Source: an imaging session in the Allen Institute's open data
# A seesaw between two groups of inhibitory neurons while a mouse watches a motionless picture

A mouse runs at a steady pace in front of a pattern of stripes that does not move. Nothing changes on the screen or on the wheel. Yet in its primary visual cortex, some ninety small inhibitory neurons near the top of layer 2/3 switch on together and stay on for seconds. As they do, about twenty larger inhibitory neurons, among the most visually selective in the tissue, fall quiet. The longer the picture has stood, the more likely this becomes. When the picture changes, the balance tips part of the way back within a second.

This seesaw is the most distinctive feature of one hour of recording from one mouse, early in training. The same hour shows that inhibitory cells hold a specific signature of a static picture for as long as it could be followed, and that most of the changes this mouse "missed" still registered in its cortex and its stride.

## The cells and the task

Cortical inhibition comes from several families of neurons. Parvalbumin cells broadly track the activity of their excitatory neighbours. Somatostatin cells favour large, strong stimuli and inhibit most other cell types. VIP cells mainly inhibit somatostatin cells, and are inhibited by them in return (Dipoppa et al., 2018; Millman et al., 2020). Layer 1 has further types of its own.

In this head-fixed, four-month-old male, inhibitory neurons of all families carried the calcium indicator jGCaMP8s. Eight planes, each 400 µm across and lying 36 to 312 µm deep, were imaged about 11 times a second. They yielded 480 cell bodies, once likely duplicates between planes were set aside. The recording does not reveal any cell's family, so every such assignment below is a guess. Activity is given in SD, each cell's standard deviation over the hour.

The task was the first stage of the Allen Institute's change-detection training (Groblewski et al., 2020). A stationary grating filled the screen continuously. It switched between vertical and horizontal 302 times, typically every 10 seconds, and a lick within one second of a switch earned water; 14 switches brought water free. Each orientation came in two versions, rotated by half a turn, which by the published design swaps the black and white bars. I call these twins. Premature licks postponed the next switch, so some pictures stood for half a minute or more. The mouse ran for 64% of the session, at about 20 cm/s.

## Two groups take turns

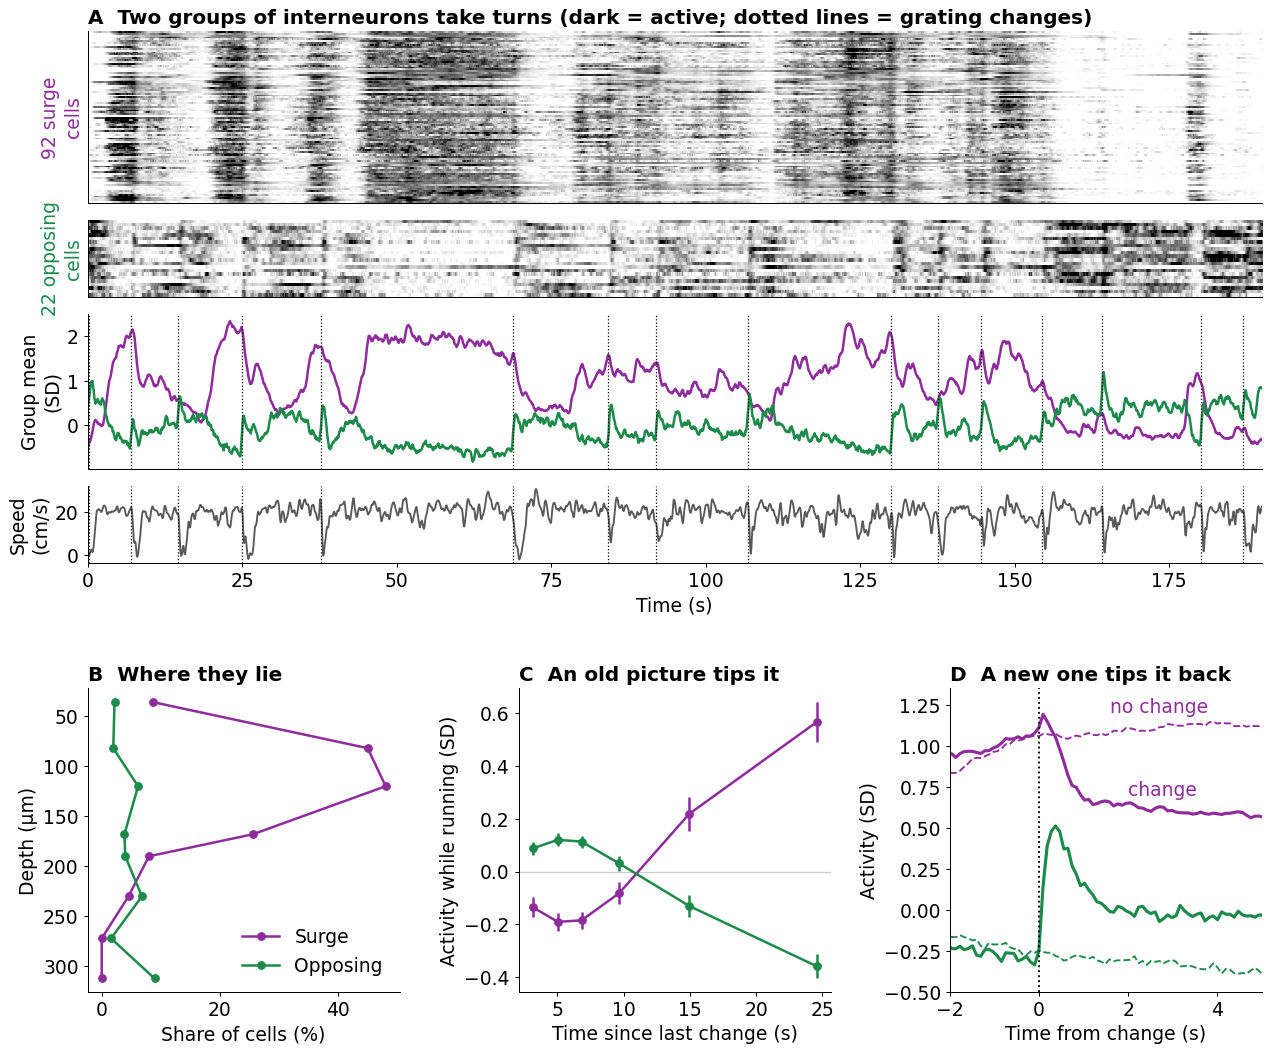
During steady running, one slow fluctuation accounted for 19% of the activity left unexplained by grating, speed and drift. Most cells followed it a little. Ninety-two followed it closely (correlation above 0.6), and I call them surge cells. Twenty-two moved against it (below −0.2), and I call them opposing cells. These are the two ends of a continuum, but the ends look very different (panel A shows the most intense stretch of the hour).

Surge cells formed a shallow band (panel B). They made up 45% of the cells at 82 µm and 48% at 120 µm, but only 9% at 36 µm, and none of the 130 cells in the two deepest planes. Their bodies were small, about 11.6 µm across. They had only mild preferences among the gratings and barely answered a change, rising by 0.08 SD. Together they produced 62 surges, episodes above 0.75 SD for more than two seconds. The median surge lasted 6 seconds and the longest 26. The group was above that level for 20% of steady running and under 1% of rest. Surges came in spells, filling 72% of running time between minutes 20 and 25 but 4% in the last ten minutes.

Opposing cells were scattered through all depths and were larger, about 14 µm across, even when compared at similar depths. They answered a change with 0.58 SD, seven times as much as the surge cells. Eighteen of the 22 were strongly selective among the gratings. None of the 92 surge cells was, partly because the surges swamped their preferences.

The two groups were close to mirror images. When the cells were picked from one half of the data and followed in the other, the group averages correlated at −0.77 and −0.81, allowing for grating, speed and drift; time-shifted controls never went below −0.2. The opposition was not created by correcting for the glow of surrounding axons and dendrites, the neuropil. All 22 opposing cells dimmed in their raw fluorescence while the neuropil around them brightened. Surges bore little relation to running speed (−0.14) and none to licking (0.02). At rest, with the surge cells mostly quiet, the opposition faded (−0.02, or −0.3 under a harsher subtraction of neuropil).

Surges cost the opposing cells much of their signal. When surge cells were most active, the gap between an opposing cell's best and worst grating shrank from 1.11 to 0.64 SD. The other strongly selective cells, by definition those little suppressed, kept their gap (0.77 against 0.84 SD), and the population as a whole identified the grating almost as well as before.

The probable mechanism is the mutual inhibition between VIP and somatostatin cells. Small, superficial, active during running and weakly driven by a large grating is a good description of VIP cells. The opposing cells behave like somatostatin cells. On this reading, running does not simply turn VIP cells on. It brings the circuit into a range where the balance can swing widely, by degrees, with one or two full surges per minute of running. Correlation cannot prove that the groups inhibit each other, however. The pupil was not available, and a wave of arousal or a shift of gaze could push them in opposite directions.

## An old picture tips the balance and a new one pushes it back

The surges were not randomly timed (panel C, where zero is the running average). Between 2 and 8 seconds after a change, the surge cells were high for 13% of running time. Beyond 12 seconds they were high for 37%. The shift happened within single presentations. In 48 long ones with running both early and late, surge cells rose in 40, by 0.61 SD on average, and opposing cells fell in 42, by 0.37 SD. Speed stayed near 21 cm/s. The rise was larger after a reward (0.9 SD) but also occurred without one (0.5 SD), so it is not merely recovery from drinking.

A new grating pushed the other way (panel D). On 29 occasions a change arrived while the surge cells were active, and the mouse ran on without licking. The opposing cells jumped, and the surge cells dropped from 1.04 to 0.64 SD, about halfway to their running average. At matched moments without a change they stayed at 1.09. The mouse did brake briefly at these changes, but nine spontaneous slowdowns during similar activity produced no drop.

Other work shows that VIP cells prefer weak stimuli and somatostatin cells strong ones, and models use their antagonism to set the gain of the cortex (Millman et al., 2020). My guess is that an unchanging picture gradually becomes a weak stimulus. As the drive to the opposing cells adapts, their grip loosens until the surge cells escape. A fresh picture restores the drive.

Expectation is an equally good explanation. In mice trained on flashed images, VIP cells ramp up between familiar images and are suppressed when the next one appears (Garrett et al., 2020). The cells here trace a similar shape, stretched over tens of seconds. Changes never came less than 6.8 seconds apart, and the surge cells began to climb just as the next one became possible. One session cannot say whether they register a fading input or a lengthening wait.

## Inhibition holds the picture, including which bars are black

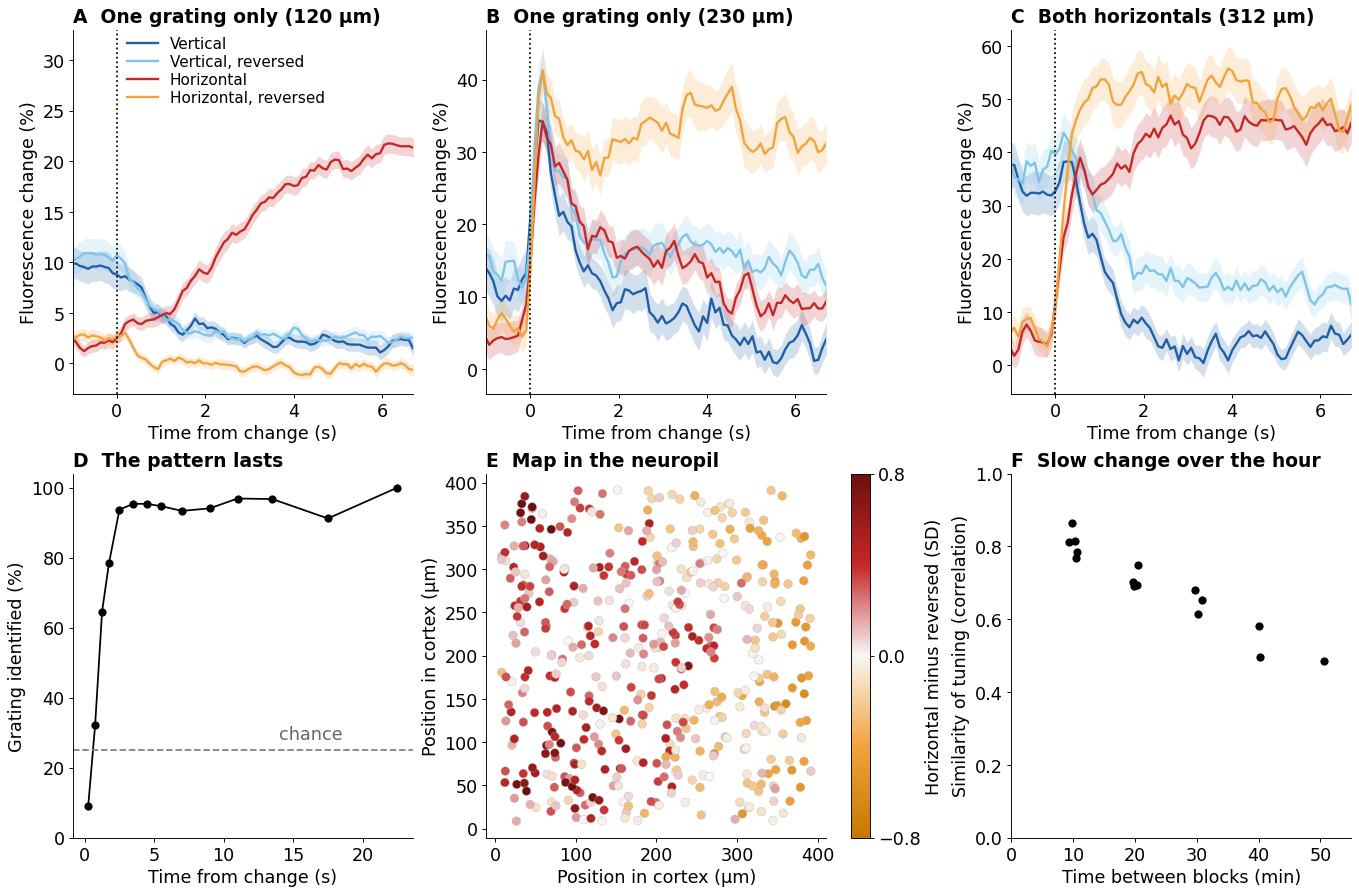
Although the opposing cells sagged with time, the population did not lose the picture. Between 3.5 and 6.5 seconds after a change, 354 of the 480 cells (74%) still depended on which grating was present, allowing for running, reward and drift. In most the dependence was modest. In 84 it was strong, meaning that the grating explained over a fifth of their remaining variation from trial to trial. These cells were mostly deep: 43 of 130 in the two deepest planes, against 3 of 97 in the two shallowest. Seventy-four of the 84 preferred a horizontal grating.

The surprise is what the cells distinguished. Interneurons in this area are generally only weakly selective for orientation (Bugeon et al., 2022), and a cell that pooled many neighbours might be expected to ignore the exact position of the bars. Yet 298 cells told a grating from its twin, and twins differed about as much as gratings at right angles did (0.22 against 0.23 SD in the median tuned cell). A tuned cell's second favourite was the twin of its favourite in only 37% of cases, where chance gives 33%. Some cells stayed active for a single grating (panels A and B), while others did generalise across twins (panel C). The differing levels before time zero reflect the previous picture.

The sustained pattern identified which of the four gratings was on the screen in 96% of held-out trials, against 25% for shuffled labels. It worked at rest (91%) and during running (98%), whereas running speed alone gave chance performance. The pattern took two to three seconds to replace its predecessor, then stayed above 90% accuracy out to 25 seconds, by which point only 16 presentations remained (panel D). The slow start largely reflects lingering calcium from the previous picture, since estimated firing already identified about three quarters of new gratings within half a second.

The neuropil hints at a mechanism. Its preference between the two horizontal twins reversed from one side of the 400 µm field to the other (panel E). The gradient ran the same way in all eight planes, with an overall correlation of 0.66 with position. This is what one would expect if the bars themselves were laid out across the cortical map of visual space. An interneuron could then inherit a preference for one twin simply by pooling inputs that look at the same bright bar, dark bar or edge.

That account is incomplete. The vertical twins produced no comparable gradient. Cell bodies followed the horizontal gradient only weakly (0.26), and not at all once their local neuropil was discounted. Their own selectivity, about four times that of the neuropil, survived this discounting intact. Individual cells therefore have preferences that their location does not explain. Because the screen held so few pictures, even the bias towards horizontal may reflect where the bars happened to fall.

## Preferences persist but loosen over the hour

Of the 295 cells that were tuned in the first half hour, 69% had the same favourite grating in the second. Noise does not explain all the switching, since agreement was 82 to 89% between sets of trials interleaved in time. Among the strongly selective cells, the similarity of tuning declined steadily, from 0.81 between blocks ten minutes apart to 0.49 at fifty minutes (panel F).

It would be rash to call this learning. The focal planes drifted by 8 to 17 µm, about the width of a cell, and changes in the strength of a cell's tuning closely followed changes in its brightness (0.76). Focus is not obviously the whole story, because the 43 tuned cells with steady brightness were no more faithful to their favourite (58%). Nor did comparing only running trials improve the match. For a signal that depends on where the bars fall, a slow shift of gaze is the simplest remaining guess.

## The cortex and the legs register changes that the tongue ignores

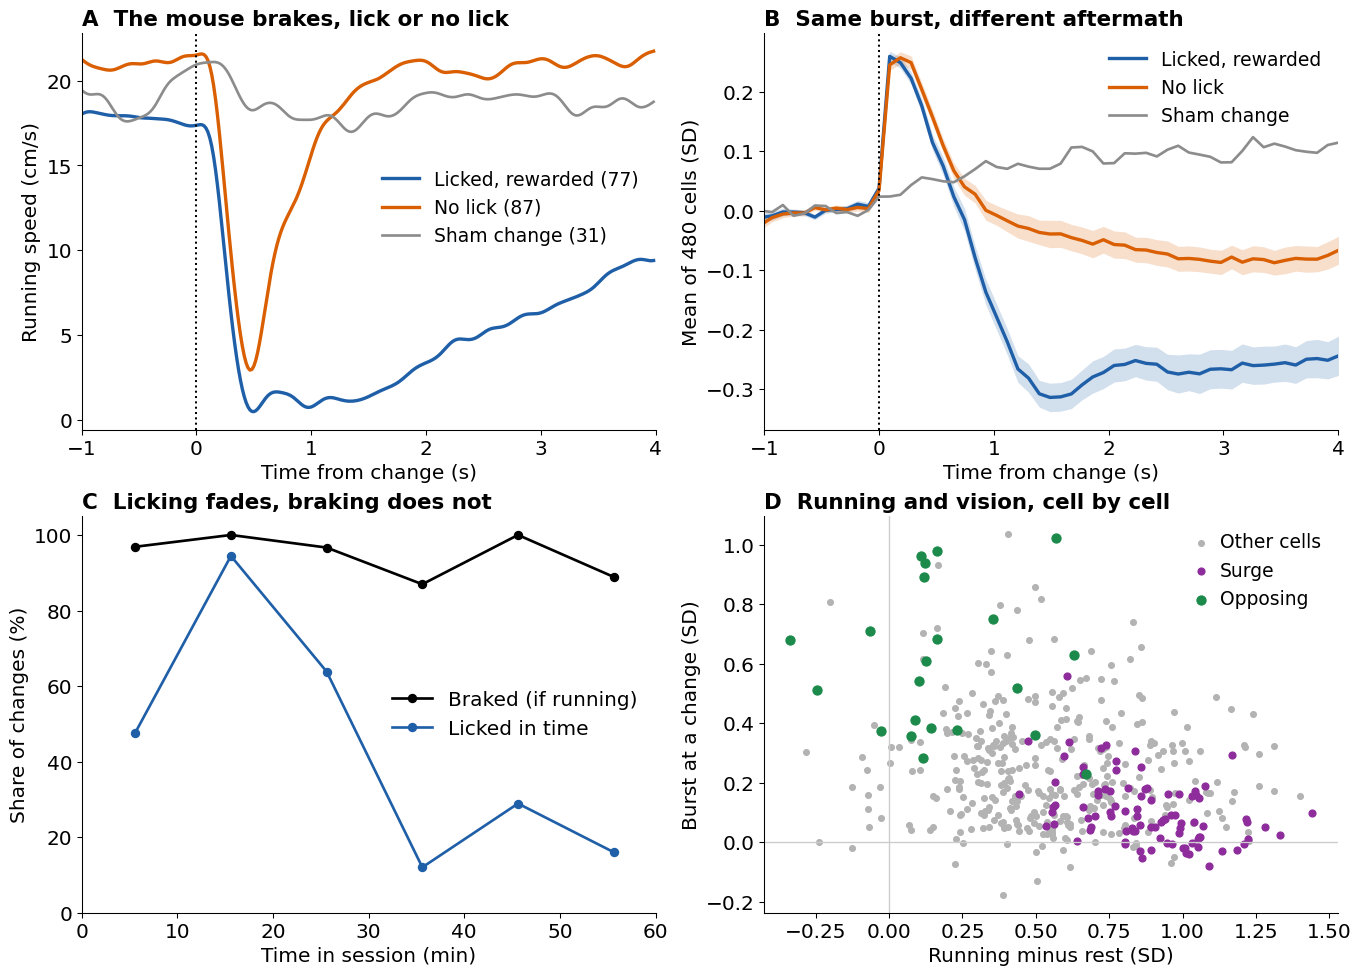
By its licks, the mouse performed well and then fell to chance. In the first 31 minutes it answered 72% of changes and 3 of 20 sham changes, in which the picture stayed the same. Afterwards it still licked sporadically, but answered only 16% of changes, no better than its 4 of 22 shams.

Its legs behaved differently (panels A and C). When running, the mouse cut its speed by more than half at 200 of 213 changes. It did so at all 77 that it answered, and also at 76 of the 87 that drew no lick at all. The same braking followed 4 of 31 sham changes and 2.5% of random moments. Speed had halved by 0.28 seconds, well ahead of the typical lick at 0.75 seconds. In the last ten minutes the mouse still braked at 89% of changes.

The interneurons were just as constant (panel B). Each change set off a burst that was fully developed in about a tenth of a second. It was detectable in 85% of cells, or 57% under the harsher subtraction of neuropil, and it was larger in the four deeper planes than in the four upper ones (0.30 against 0.18 SD). During running it averaged 0.23 SD on both hits and misses, and fewer than ten cells differed between the two, allowing for time in the session. The burst was not a by-product of braking. It was present when the mouse was already still (0.27 SD) and nearly absent at spontaneous brakes (0.04 SD).

The burst is probably feedforward and local excitation recruiting inhibition, whatever the animal then decides. Most missed changes thus reached both cortex and legs, and the choice to lick was presumably made downstream, where thirst has a say. Sudden light is known to arrest running mice through an innate pathway involving the superior colliculus (Visser et al., 2024). The brake here could be that reflex, which need not mean that the mouse noticed the change, or a learned preparation to lick that outlasted accurate licking.

## Running lifts nearly every cell, and stopping mimics a reward signal

Running raised the activity of 446 cells (93%) and lowered it in only five. With the harsher neuropil subtraction the counts were 370 and 20. The median rise, 0.58 SD, was three times the median burst at a change. This agrees with reports that running excites all the main interneuron families during visual stimulation (Pakan et al., 2016). Strongly selective cells kept largely the same grating preferences in both states (correlation 0.83).

The two ends of the seesaw differed sharply (panel D), as expected of groups defined by surges that accompany running. Surge cells gained 0.87 SD from running and opposing cells only 0.1 to 0.2. If the opposing cells receive the same boost as their neighbours, extra inhibition from the surge cells may be cancelling it.

This dependence on running creates an illusion. Between 1.5 and 3 seconds after a rewarded change, 353 cells dropped below their earlier level, and the population fell by 0.27 SD. It looks like widespread suppression by reward. But the mouse had stopped to drink. On 21 rewarded trials when it was already still, there was no fall (+0.07 SD), whereas 17 stops without reward brought one of 0.18 SD. The large difference between hits and misses after the burst is therefore best explained by the halt.

## When the grating is gone

The session offered only about 20 seconds of presumably blank screen at either end, so these observations are single episodes. Before the task, the mouse ran at the same speed as in the minutes that followed, yet at least 21 of the 22 opposing cells were less active than they later were under a grating. The surge cells held a steady level, and the two groups did not alternate. The seesaw may need both running and a picture.

When the last grating vanished, the surge cells leapt by 1.4 SD, more than after any of the 302 changes, while the opposing cells fell quiet over the next few seconds. Across all cells, the size of this leap followed how closely a cell had joined the earlier surges (0.52), and was unrelated to its burst at a change (−0.02). The mouse also halted within three seconds, so surprise may have contributed. Still, removing the picture recruited much the same cells that had been rising unprompted in front of it. That fits the idea that, to this part of the circuit, a picture left standing long enough begins to resemble no picture, even while other interneurons go on reporting exactly which one it is.

